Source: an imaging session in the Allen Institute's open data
# One grating, two signs: layer 2/3 of visual cortex in a mouse that sprints and rests

A high-contrast grating that fills the screen is the classic way to excite primary visual cortex. In the upper layers of this mouse's cortex it raised total activity only while the animal ran. When the mouse sat still, the same grating made the excitatory population quieter, and activity returned when the screen went blank.

The session holds two further surprises. A few cells gave large responses when a small grating disappeared. And each kind of stimulus, even a natural film as against natural photographs, had its own set of most active cells. Throughout, the circuit's response depended heavily on the animal's state, the direction of its eye and what had just been on the screen.

## The circuit and the experiment

Layer 2/3 of primary visual cortex receives visual signals largely by way of layer 4. Its pyramidal cells combine them with input from their neighbours and from higher areas, and pass the result on to other parts of cortex. Other work shows that these cells fire sparsely under strong inhibition. Somatostatin interneurons inhibit them most when stimuli are large and strong. A second class, VIP interneurons, inhibits the somatostatin cells and becomes active during running.

This session, from the Allen Institute's V1 Deep Dive project, followed excitatory cells for an hour in a male mouse nearly four months old. The cells made the calcium indicator GCaMP6s and were imaged six times a second in six planes, 146 to 226 µm deep. Many appeared in more than one plane, so 1,625 outlines amounted to about 1,177 cells. "Activity" below means firing inferred from calcium. The neuropil, the mesh of axons and dendrites between the cell bodies, gave a second, pooled signal.

The head-fixed mouse had no task. It saw drifting gratings of two stripe widths, either full-screen or in a small patch near the cells' receptive fields, each lasting two seconds with one second of grey between. It also saw flashed spots, five minutes of grey, a loop of 12 photographs, a set of 118 photographs, and a 30-second film shown 30 times. It ran for 27% of the time, at a median 47 cm/s, and its pupil was then 1.5 times as wide as at rest.

The basic visual properties were ordinary. Spots revealed a receptive field in 22% of cells, 44% distinguished between gratings, and about half followed the film once the neuropil's contribution was removed. The patch evoked 1.6 times as much activity as the full screen at rest and 2.1 times as much during running, the familiar suppression by the surround.

## Running reverses the response to a large grating

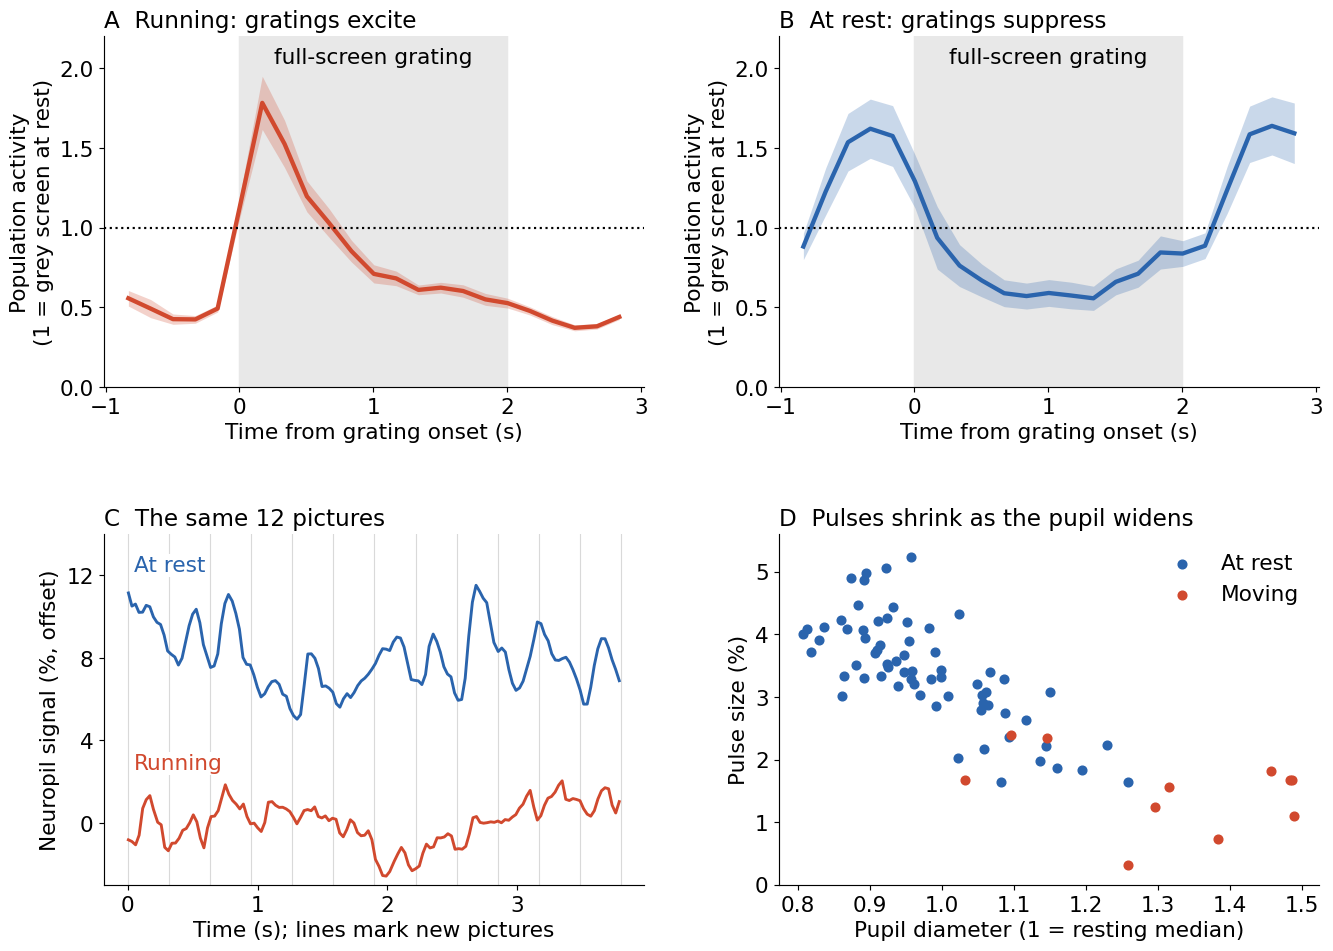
During running, the population was 2.3 times as active under a full-screen grating as in the grey gap that followed (panel A; 92 trials, 95% interval 1.9 to 2.6). At rest the ratio was 0.46 (panel B; 57 trials, interval 0.34 to 0.64). The reversal appeared in both grating blocks, 45 minutes apart, and was unchanged on trials without rapid eye movements. The small patch produced no net change at rest.

Most of the reversal came from the gaps. Running raised activity during the grating by about 30%, but cut activity in the gap by 73%. It also roughly halved activity during the long grey period. The grating thus stood out in the running mouse mainly because the background had gone quiet.

The resting cortex still saw the grating. Tuned cells answered their preferred stimulus in both states, about 1.6 times as strongly during running. The population identified which of 12 directions had been shown on 77% of resting trials and 89% of running trials. What the grating removed at rest was background activity. The cells that were busiest on a plain grey screen were hit especially hard, falling to about a quarter of their level in the gap.

The neuropil reversed too, brightening by 3.0% under the grating during running and dimming by 2.5% at rest, and some of its signal leaks into the cells. Counting only large calcium transients that clearly belonged to cell bodies, the ratios were 2.0 and 0.70. The reversal therefore survives, but the resting suppression is smaller, and clear only for the finer stripes. The overshoot above the usual grey level in panel B does not survive, and may belong to the neuropil.

A likely mechanism is that the resting network generates its own waves of activity, which a large grating quenches by recruiting inhibition. Running would already have removed those waves, leaving only the excitation to be seen. Ayaz and colleagues (2013) found that running weakens surround suppression and increases spontaneous firing, but neither happened here. Simple release from inhibition is also unlikely to be the whole story, because running raises the activity of all three main interneuron classes during visual stimulation (Pakan and colleagues, 2016).

## The resting cortex pulses with each picture

Photographs arrived about three times a second, and the neuropil answered each with a pulse that peaked after roughly 0.17 s (panel C above). The pulses were larger in the less aroused animal. For the same 12 pictures they measured 2.4% of baseline fluorescence at rest and 1.2% during running.

Locomotion was not required. While the mouse sat still, pulses shrank steadily as the pupil widened (panel D; rank correlation −0.73 across the larger picture set). The same held for flashed spots (−0.66), where overall screen brightness barely changes. Stray light from the screen would not depend on the pupil in this way.

The cells' message moved in the opposite direction. The pattern of active cells repeated from one loop to the next with a correlation of 0.39 during running and 0.17 at rest. Part of that advantage may come from gaze, which was steadier during the long run. For the film, with gaze matched, the advantage was smaller but still present, 0.40 against 0.31.

A large pooled pulse is therefore a poor guide to how well the cortex represents a picture. Voltage imaging has likewise shown that arousal reduces phasic responses to trains of stimuli (Shimaoka, Harris and Carandini, 2018). The resting network may answer each change of picture in unison and then fall quiet, while the aroused network stays engaged. In keeping with this, the average neuropil level during the picture loop was higher during running even as its pulses shrank.

## A few cells announce that the patch has gone

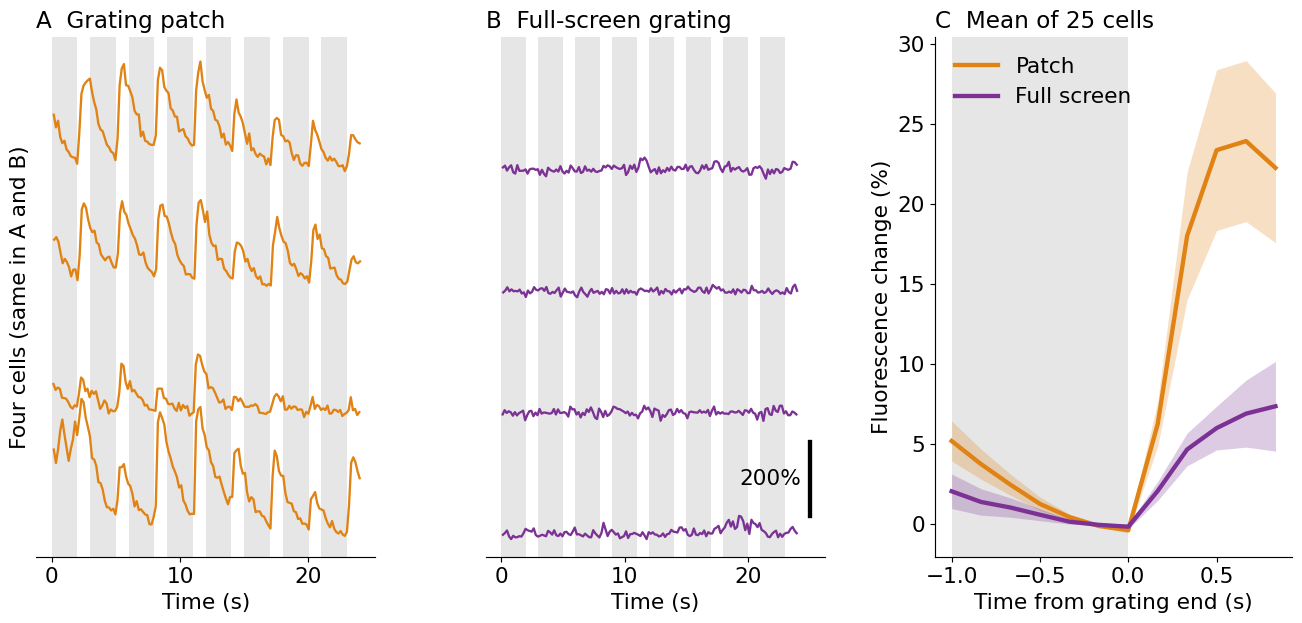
Twenty-five cells, 2% of the population, responded when the grating patch vanished (grey bands mark the gratings), though most did so on fewer than half the trials. They supplied under 3% of all activity while the patch was on, and 39% in the half second after it ended. The five strongest began to brighten 0.1 to 0.15 s after the patch disappeared. Their fluorescence rose by 65% on average, with a clear response on 60 to 82% of trials. They cared little which orientation had been shown, scoring about 0.1 on a selectivity scale from 0 to 1, against 0.37 for a typical tuned cell.

Size mattered greatly. The 25 cells brightened by 23% after a patch and by only 6% after a full-screen grating, although both stimuli covered the same spot. This was not a product of picking the best responders: ten cells chosen in the first patch block brightened by 49% in the second, against 7% after full-screen gratings. The preference held both at rest (18% against 5%) and during running (42% against 7%).

These cells were not keeping time with the three-second rhythm, because no burst came on the eight trials in which the patch was omitted. Nor were most of them simply cells that like grey. Only one of the five strongest was highly active throughout the long grey period.

One candidate mechanism is rebound from inhibition, which pyramidal cells in anaesthetised mice can show after interneurons are driven artificially (Shapiro, Michaud and Crowder, 2025). Rebound alone would predict a larger burst after the full screen, which should inhibit more. My guess is that the patch leaves a locally adapted region within an unadapted surround, in effect an afterimage with an edge, and that these cells respond to it. A small brightness mismatch between patch and background could do something similar.

## Each kind of stimulus has its own cast

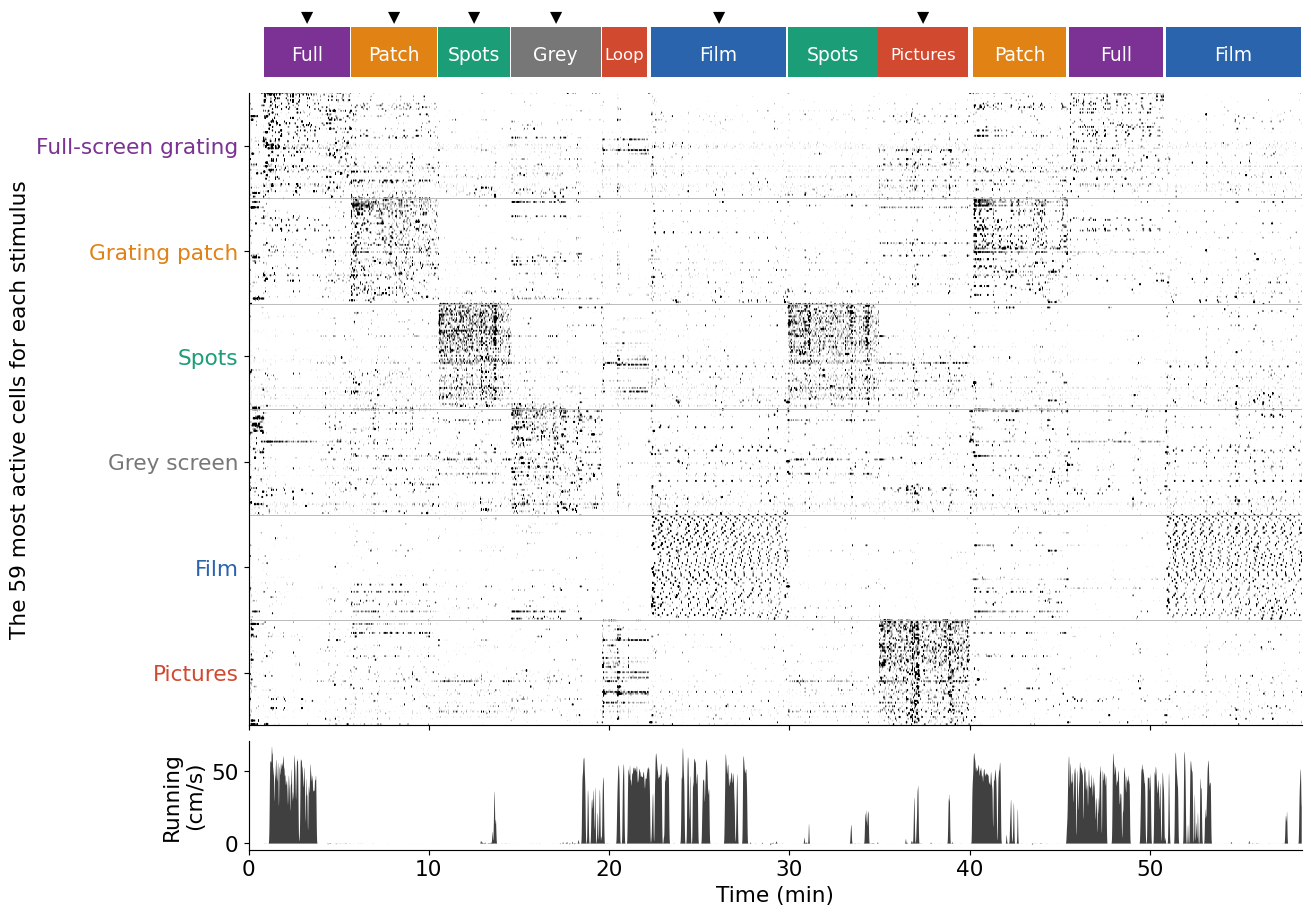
In any stimulus block, the most active 5% of cells, 59 in all, produced between 44 and 76% of the large calcium transients. Membership of this group changed almost completely with the kind of stimulus. In the figure, each band of rows holds the cells chosen in one block, marked by a triangle, and follows them through the hour.

When a stimulus returned, so did its cast. The two film blocks shared 47 of their 59 leading cells, the spot blocks 45, the patch blocks 34 and the full-screen blocks 31. These repeats were about 20 to 45 minutes apart, which rules out slow drift of the tissue as the cause of the turnover. Related stimuli shared fewer: about 20 cells for the two sets of photographs, and a dozen or so for the two grating sizes. Unrelated stimuli shared a median of three cells, just what chance predicts. Even the grey screen had leaders of its own, sharing at most 11 with any other block.

The two natural stimuli behaved as unrelated ones. Neither film block shared a single leading cell with either photograph block, although that is not far below chance and several other pairs of blocks also shared none. With the mouse at rest, film and photographs shared at most one. Leaders from the first film block were 7.6 times as active in the second film block as during the 118 photographs. The casts were largely intermingled in the tissue, and they were not opposing camps: across all cells, activity during film and photographs was weakly positively related (rank correlation 0.20).

No fixed elite of excitable cells dominated this circuit. High thresholds and shared inhibition probably let only the best-matched cells through at any time. The split between film and photographs may reflect timing, since one moves smoothly and the other changes abruptly, but the two also differed in content.

## The eye, more than the clock, changes the response to a film

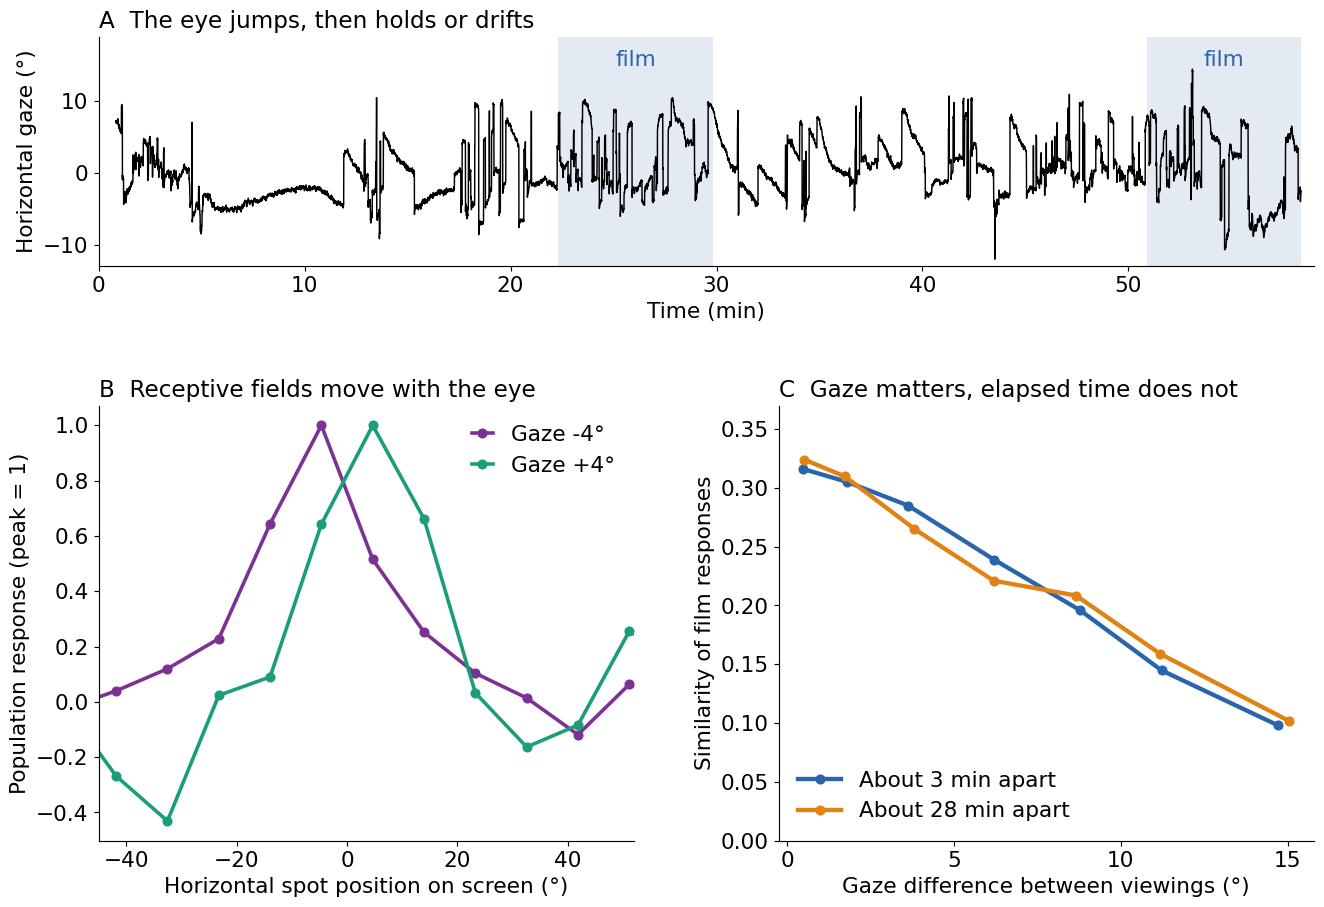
This mouse's gaze stayed mostly within a horizontal range of about 14°, an approximate scale taken from the cells' own receptive fields. The eye made jumps of typically 6°, about ten a minute in and around runs and one a minute at rest. After a jump it could stay off centre for tens of seconds or longer (panel A).

Receptive fields travelled with the eye (panel B). Between the two outer thirds of gaze position, 128 of 155 measurable fields shifted in the same direction, by a median of one spot width, about 9°. Allowing for gaze improved the prediction of held-out responses to spots, whereas gaze taken from the wrong moments made it worse.

The consequences for the film were large (panel C). In the resting mouse, two viewings of the same moment evoked population patterns that correlated at 0.31 when gaze agreed within 2.5°. When gaze differed by more than 10°, they correlated at only 0.12. Elapsed time had no detectable effect: with gaze matched, the correlation was 0.31 for viewings about 3 minutes apart and 0.32 for viewings about 28 minutes apart.

The mechanism needs no plasticity. These cells are tied to the retina, so a displaced eye hands each of them a different piece of the scene. Part of what looks like unreliability is a faithful response to a different input. Film responses are known to drift over weeks in ways that eye movements do not explain (Marks and Goard, 2021). Within this half hour, the pattern showed no such drift.

## Beginnings evoke a surge that fades in seconds

All ten stimulus blocks opened with a burst. Activity in the first three seconds was 1.6 to 4.8 times its later level, with a median of 2.6. By 9 to 15 seconds the median had fallen to 1.2. Six blocks began with the mouse still, so running was not needed. The first viewing of the film evoked twice the activity of later viewings, and the second only 1.2 times as much. After a 21-minute break from the film, the first viewing reached 1.4 times, no more than several later viewings did.

Starting to run could also set off a surge, most clearly during photographs. Three runs that began during the picture loop raised activity to 2.3 to 5.1 times the resting level in their first two seconds. A full minute of steady running held it at only 1.2 times. Most runs did less. Across 40 that began during a stimulus, the median was about 1.5 times, and it was only 1.2 during the film and 1.0 during full-screen gratings. Five runs that began on the grey screen produced no surge (0.6 to 0.9 times).

Runs and eye movements went together, and the two cannot be fully separated here. Twenty eye jumps made at rest during the film were themselves accompanied by a brief doubling of activity over the preceding level. A plausible common cause is that a new stimulus, a new gaze or a rise in arousal each engages synapses that have not yet adapted, and that synaptic depression and inhibition then catch up. Brief depolarisation followed by hyperpolarisation at the start of running has been seen in this area (Shimaoka, Harris and Carandini, 2018).

Over the hour there was no general fatigue. Activity in the second film block was 9% above that in the first, and activity under patches at rest hardly changed. Full-screen gratings were the exception, evoking 35% less in the second block during running.

## The previous picture leaves a small mark

Adaptation within a single grating was strong. During running, activity in the latter half of a full-screen grating fell to 41% of its level in the first half second. Yet nothing specific to direction could be detected after the one-second gap. At both sizes, cells answered their preferred grating about as well after a similar direction as after a roughly perpendicular one. Effects smaller than about 20% could have been missed.

Photographs followed one another without a pause, and here context did leave a mark. The 118 pictures were shown in two fixed orders. A picture's population pattern repeated with a correlation of 0.19 within the same order and 0.15 across orders. The difference had the same sign for 111 of the 118 pictures and persisted with gaze matched.

Some of this is the slow calcium signal spilling between neighbouring pictures, but probably not all. Among cells that were quiet just beforehand, a strong response to a picture in one order was about 12% smaller in the other. An effect that small would have gone unseen with the gratings, so how long the mark lasts is unknown. It would be expected if cells respond to the change from one image to the next, perhaps through brief adaptation. Nothing here requires that the circuit learned the sequence.

## What this session adds

One reading of this small volume of one mouse is that layer 2/3 carried two kinds of activity. One was shared background activity, most evident in the neuropil. It was strongest at rest, pulsed with flashed pictures, and was damped by running or by a large grating. The other was sparse and selective, tied to the retinal image and stable over half an hour. A changing balance between them would explain why one grating could raise or lower total activity while its direction remained readable. Inhibitory cells were not recorded, so their part in setting that balance remains an inference.

